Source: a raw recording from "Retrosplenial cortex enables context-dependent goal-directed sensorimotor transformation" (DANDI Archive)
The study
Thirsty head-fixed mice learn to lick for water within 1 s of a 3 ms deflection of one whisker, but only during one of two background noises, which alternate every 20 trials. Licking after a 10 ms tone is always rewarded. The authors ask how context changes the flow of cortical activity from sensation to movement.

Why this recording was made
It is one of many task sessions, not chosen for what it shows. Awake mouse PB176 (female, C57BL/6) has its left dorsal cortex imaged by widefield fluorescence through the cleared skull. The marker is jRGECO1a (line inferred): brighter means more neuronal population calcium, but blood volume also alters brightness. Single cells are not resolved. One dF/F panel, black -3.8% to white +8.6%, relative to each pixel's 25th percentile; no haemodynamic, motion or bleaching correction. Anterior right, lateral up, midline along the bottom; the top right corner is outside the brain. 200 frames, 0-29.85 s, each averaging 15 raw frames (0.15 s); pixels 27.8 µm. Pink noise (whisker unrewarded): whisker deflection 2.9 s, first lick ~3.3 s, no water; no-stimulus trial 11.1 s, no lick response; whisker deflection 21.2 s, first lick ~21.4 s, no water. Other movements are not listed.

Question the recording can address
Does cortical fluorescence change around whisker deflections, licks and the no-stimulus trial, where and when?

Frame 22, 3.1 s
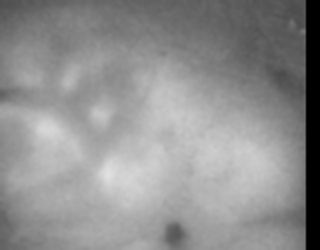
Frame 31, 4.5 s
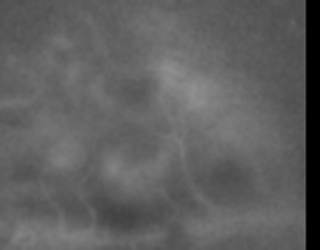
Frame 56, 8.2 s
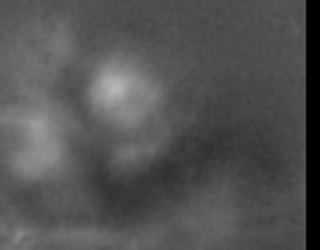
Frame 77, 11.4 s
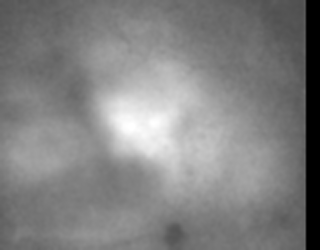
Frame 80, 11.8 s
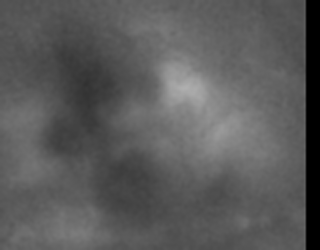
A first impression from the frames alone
The candidate deflected-whisker column lights up by itself at nearly the same place, including 0.9 s before the second deflection. Seen: a compact spot at 3.0-3.1 s, just after the deflection, reappears at or very near the same place at 13.1-13.5 s and 20.3-20.4 s, with no listed stimulus. In the last case it is similarly small and stands apart from the broad barrel burst territory. Inference: the column of the trained whisker may be a preferred site of spontaneous activation, through learning-related excitability, reactivation, contact or movement of that whisker, or expectation. A fixed optical or expression hot spot would give the same picture whenever the surroundings brighten.

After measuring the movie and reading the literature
Trained whisker's cortical spot also lights up unprompted
In one mouse's 30-second clip, the half-millimetre patch of cortex that answers the trained whisker also lit up without a listed stimulus about 5 to 14 times, but at least two other patches did so about as often, and movement of that whisker, the only untrimmed one, was not excluded.

What cannot be tested comes first. No whisker video, untrained mice or haemodynamic correction are supplied, so the cause is open. The test of a preferred site could be run, and it went against one in 4 of 5 calcium clips.

In this task only the C2 whisker is left untrimmed, and a metal particle on it is deflected magnetically. Just after the first deflection a compact spot about 0.5 mm wide appears at (100,114) px. In the same mouse's other session a spot appears within about 2 px after both deflections, although its contrast was already raised before one of them.

The same place lights without a listed stimulus at 13.05 s and 20.25-20.40 s, within 2 px of the evoked centre. There are 5 to 14 such episodes in the clip, depending on threshold and exact centre. One correction: by 13.35 s the bright spot is at a neighbouring site about 0.35 mm away.

A fixed bright patch does not explain the main clip. It should have shown in 20 bright-surround frames, and 9 have less than a quarter of the predicted contrast. In PB177 a partial gain remains possible. Averaging 15 frames, smoothing by 0.8 px and subtracting a constant per pixel cannot create a transient at one place. They could hide fast spread, merge steps, and shift the resting level; blood volume is uncorrected. A tdTomato clip from another mouse is flat. A 30 s excerpt is too short for rates.

The site is not special here. With the centre fixed by the deflection, 3 of 94 other foci in the main clip have as many or more episodes, 4 of 41 at the strict threshold. In the same mouse's other clip the site fires at most once. PB177 is the exception, leading all 64 foci at the lenient threshold but matched by 6 of 24 at the strict one. PB178 does not support a preference.

The event before the second deflection needs no expectation: a one-second window has a 21-47% chance of holding an onset. Ongoing activity along columns, or small movements of the one remaining whisker, are the likely causes. The outside-brain corner was unsettled at some events and still at others, including 20.25-20.40 s, so this weak proxy does not decide.

The passages read in the source paper give evoked averages and baseline correlations between areas. McGirr et al. (PMC7026117) had already found C2-template matches in unstimulated cortex. What is added is a single-column-sized example in 2 of 5 clips, with no evidence about learning.

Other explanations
1. Ongoing activity breaking up along barrel columns (0.46). For: several fixed foci; step to a neighbouring site at 13.35 s; event while the surround is below baseline (f60-61). Against: nothing decisive; untested directly.

2. C2 movement or contact (0.39). For: single whisker with particle; corner variation high at f60 and f87-89. Against: corner quiet at f99, f107-108, f136-137 (a weak proxy). The second focus (69,81) does not settle it: it rose after 2 of 4 same-mouse deflections only (-0.17 to 1.06; 0.39 to 0.23; 0.90 to 0.70; -0.00 to 0.76) and was -0.05 to 0.49 in spontaneous events.

3. Learning, replay or expectation (0.06). A 1.05 s window anywhere contains an event onset with probability 0.21-0.47; inter-trial time is random. No untrained comparison.

4. Fixed optical or expression hot spot (0.06). Main clip: surround explains 10% of contrast; a fixed gain of 0.33 predicts >=1.1% in 20 bright-surround frames and 9 show under a quarter, some negative. PB177 is weaker evidence: R2 0.21, gain 0.61, only 5 of 20 under a quarter, median 0.83 observed vs 1.60 predicted, so a partial gain there is possible.

5. Blood, motion or processing (0.03). tdTomato flat, but in another mouse.

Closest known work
NEAREST, opened in passages: PMC7026117, McGirr et al. 2020. Same: a C2-evoked template matched to unstimulated mouse cortex; whisker motifs occur, including in quiet wakefulness in a subset. Differs: voltage dye, hemisphere-wide template, mostly light isoflurane, no task training. Left as new: a single-column-sized focus in two task-trained mice (2 of 5 clips), a modest extension.

PMC5174115, opened in passages: review; spontaneous slow waves share features with evoked activity and are altered by prior experience. Differs: sleep or anaesthesia, no trained-whisker column.

PMC13313688, opened: same data, evoked averages and baseline correlations.

Not opened, abstracts only: PMC10015011, more local wave events in awake mice; PMC8285666, evoked widefield activity in a whisker-lick task.

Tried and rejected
Fixed-gain hot spot: rejected in the main clip, not fully in PB177. First recurrence map in other movies: unusable, picked up borders and corner flicker; replaced by a Gaussian-template detector that finds the visible evoked spots in the main, same-mouse and PB177 clips, less reliably in PB178. PB178 with a freely chosen centre: counts ran from 1 to 8, so the centre was fixed at the evoked peak. Second evoked focus as a mark of peripheral drive: dropped, rises after only 2 of 4 deflections. Pre-deflection event as expectation: compatible with chance. Neighbour comparison by grid points flattered the site, since most points are not foci; replaced by comparison with distinct foci.

